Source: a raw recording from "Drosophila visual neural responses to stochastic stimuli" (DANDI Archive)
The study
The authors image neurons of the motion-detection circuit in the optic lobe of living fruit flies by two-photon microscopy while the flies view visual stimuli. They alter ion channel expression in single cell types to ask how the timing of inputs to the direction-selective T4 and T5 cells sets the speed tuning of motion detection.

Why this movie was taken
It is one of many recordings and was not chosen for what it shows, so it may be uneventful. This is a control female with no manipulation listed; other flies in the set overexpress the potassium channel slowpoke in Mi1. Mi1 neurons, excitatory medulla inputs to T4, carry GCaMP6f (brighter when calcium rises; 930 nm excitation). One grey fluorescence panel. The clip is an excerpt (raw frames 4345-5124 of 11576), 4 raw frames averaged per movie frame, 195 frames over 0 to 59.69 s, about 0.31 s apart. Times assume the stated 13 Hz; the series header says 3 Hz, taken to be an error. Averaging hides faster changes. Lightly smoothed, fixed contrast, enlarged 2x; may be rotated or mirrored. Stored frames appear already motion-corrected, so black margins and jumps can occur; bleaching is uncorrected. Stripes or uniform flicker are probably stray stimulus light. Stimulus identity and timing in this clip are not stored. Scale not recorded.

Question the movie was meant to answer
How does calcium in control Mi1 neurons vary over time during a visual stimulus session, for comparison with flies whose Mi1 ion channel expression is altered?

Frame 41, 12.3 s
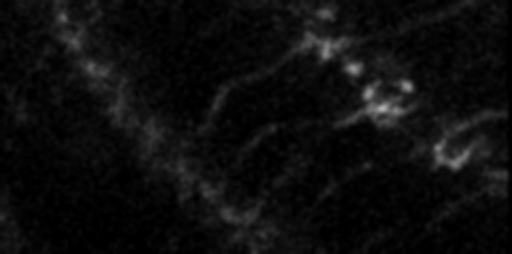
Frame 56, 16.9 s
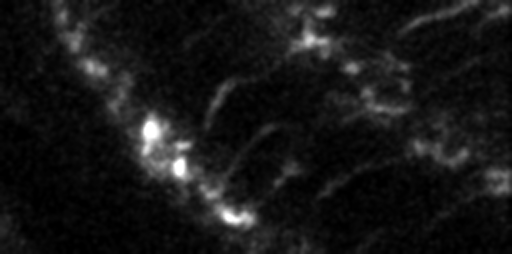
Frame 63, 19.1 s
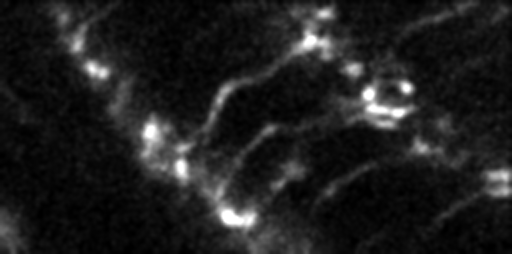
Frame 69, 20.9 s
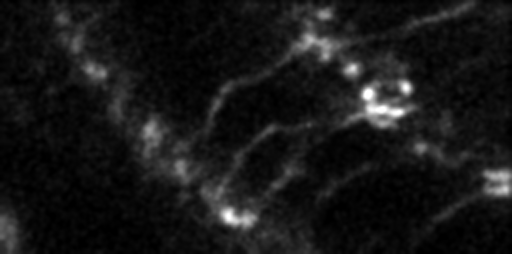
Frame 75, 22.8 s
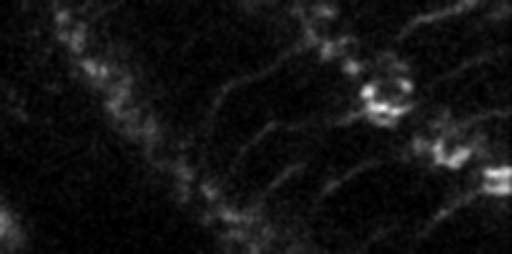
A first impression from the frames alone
Neurite signal seems to lag and outlast arbor signal. Seen: when the large cup is rising (19.1, 38.8, 39.1 s) its ring is bright but its neurite is weak. Later in the same bouts (20.9, 22.2, 40.9 s) the neurite is clear, and during falls (12.3, 23.7, 24.0 s) it remains distinct although the ring has dimmed. The knob's deep-going process is similarly more conspicuous than its arbor at 44.3 s. The neurite-to-arbor ratio therefore seems to depend on direction, which a fixed scaling of one calcium signal does not give. Established: a thin process has a high surface-to-volume ratio, so with equal extrusion it would tend to clear calcium faster, not slower. Inference: calcium may enter mainly at the arbors and reach the neurite by diffusion, or the neurite may have less extrusion or more buffering. Slow neurite calcium would make neurite ROIs a poor readout of Mi1 timing.

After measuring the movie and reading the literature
Calcium signal in Mi1 cables trails arbors slightly
In two or three of five cells in one recording of a fly visual neuron, the calcium signal in the thin connecting cable runs about 0.1 to 0.3 seconds behind the bushy arbor beside it, but in none of 23 cables in five other recordings is the delay that large, and the cause is untested.

Two limits come first. The deciding tests, full-rate frames with a calcium-independent label or a faster indicator, could not be run, and the size of the effect did not repeat: none of 23 cables in five other movies lags by 0.15 s or more.

Mi1 neurons have bushy arbors in certain medulla layers, joined by a thin cable. The first reader noticed that the cable beside one large cup brightened late and stayed lit after the cup dimmed. The pixels agree. At 19.1 s the cup is at 0.92 of its range and the neurite at 0.54; at 24.0 s they are at 0.03 and 0.19. The neurite runs 0.15 s behind without background subtraction and 0.23 s with it, and neither clipping, a static nonlinearity nor one odd bout explains this. Averaging four frames treats both regions alike, and a planted zero lag stays zero. Both halves of the clip agree.

The claim must be narrowed. Of five cables in this movie, three lag by at least 0.15 s using the median arbor patch, but only one using the best-matching patch; the top cell and the knob process are nearly synchronous. The edge cup is weak, since two patches within its arbor differ as much as arbor and cable do. The far "neurite" probably belongs to another cell, and half-fall times do not consistently differ, so "outlasts" is only a small tail.

Elsewhere the sign leans the same way: 14 of 23 intervals lie above zero and none below. However, arbor-against-arbor controls give six above and six below out of 26, so no single small lag is convincing; only the one-sidedness is.

The cause is untested. Diffusion from arbors predicts lag growing with distance. It grows over the first pixels beside two cups, but not steadily further on, and along the top neurite it nearly vanishes at a distant bright bend. A simpler account is that GCaMP6f responds more slowly where calcium is lower: identical calcium timing with an assumed two- to fourfold difference gives 0.03-0.16 s. That covers the small lags, and the large ones only in their raw, conservative form. Earlier-active neighbours mixed into the arbor region contribute for the large cup, where including them cuts the time constant from 0.45 to 0.15 s, but not for the edge cup.

The source paper could not be opened. The nearest paper read, PMC6079023, images Mi1 and ties delay to indicator kinetics but compares no compartments. What is left as new is one measured arbor-to-cable lag, in a few cells of one recording, of modest practical weight.

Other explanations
1. Optical mixing of earlier-active neighbouring columns into the arbor ROI (about 45%, not exclusive). FOR: with other cells as regressors the large-cup tau falls from 0.45 to 0.15 s [0.10, 0.30]; the top cell leads the cup by 0.9 s; the lag depends on arbor patch (0.08-0.77 s). AGAINST: tau stays above 0; edge-cup tau stays 0.40 s and lower-right 0.50 s.
2. Entry at the arbor and diffusion into the cable, the reader's idea (about 20%). FOR: sign; large cup 0.13 s next to the cup, 0.26 s 16 px further; edge cup 0.05 then 0.14 s. AGAINST: large cup then 0.20 s at the next window; no steady growth along the top or knob cables nor clearly in 9 cables of four other movies (late windows of one are noisy).
3. Different buffering or extrusion in the neurite (about 15%): not testable here.
4. Background over-subtraction: inflates the lag but raw traces lag 0.15 s; not the sole cause.
5. Clipping: never-clipped pixels give 0.24 s; rejected.
6. Motion: shift SD about 0.5-0.6 px; residual correlates 0.22 with shift, -0.47 with cup derivative. In-plane motion unlikely; axial motion not excluded.
7. Frame averaging or scan timing: averaging four frames acts alike on both ROIs, a planted zero lag is recovered as zero, and arbor-arbor pairs on different rows of the large cup lag 0.02 s or less by cross-correlation. It cannot make the sign but hides true sub-frame timing.

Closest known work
Nearest opened: PMC6079023, Mi1 imaged in layers M8-10 with inverse indicators. Same: Mi1, and delay to peak depends on indicator off-rate. Differs: one ROI, ex vivo, no cable comparison.
PMC6664352 (opened), review. Same: calcium signals larger at terminals than in flanking axon; fluorescence is calcium convolved with the indicator response. Differs: mammalian, no cable lag in the passages read.
PMC10901804 (opened), mouse starburst cells. Same: compartments of one neuron differ. Differs: cell and species, no arbor-to-cable lag in the passages read.
Other hits seen only as titles or abstracts. From memory and not found: a 2016 subcellular voltage and calcium study in fly medulla cells.
Left as new: only the measured in vivo arbor-to-cable lag in Mi1, large in up to 3 of 5 cables of one movie.

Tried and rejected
Rejected as sole cause: clipping, background choice, static nonlinearity, one odd bout, in-plane motion; row-dependent timing; repeated frames (none in all six movies); excerpt choice within the clip (both halves agree). Rejected parts of the claim: far neurite as part of the large cup, a similar lag at the knob process, repetition at the same size elsewhere (0 of 23). Distance profiles do not show simple diffusion. Rejected as evidence: single derivative-lag intervals, since 12 of 26 arbor-arbor controls also exclude zero.

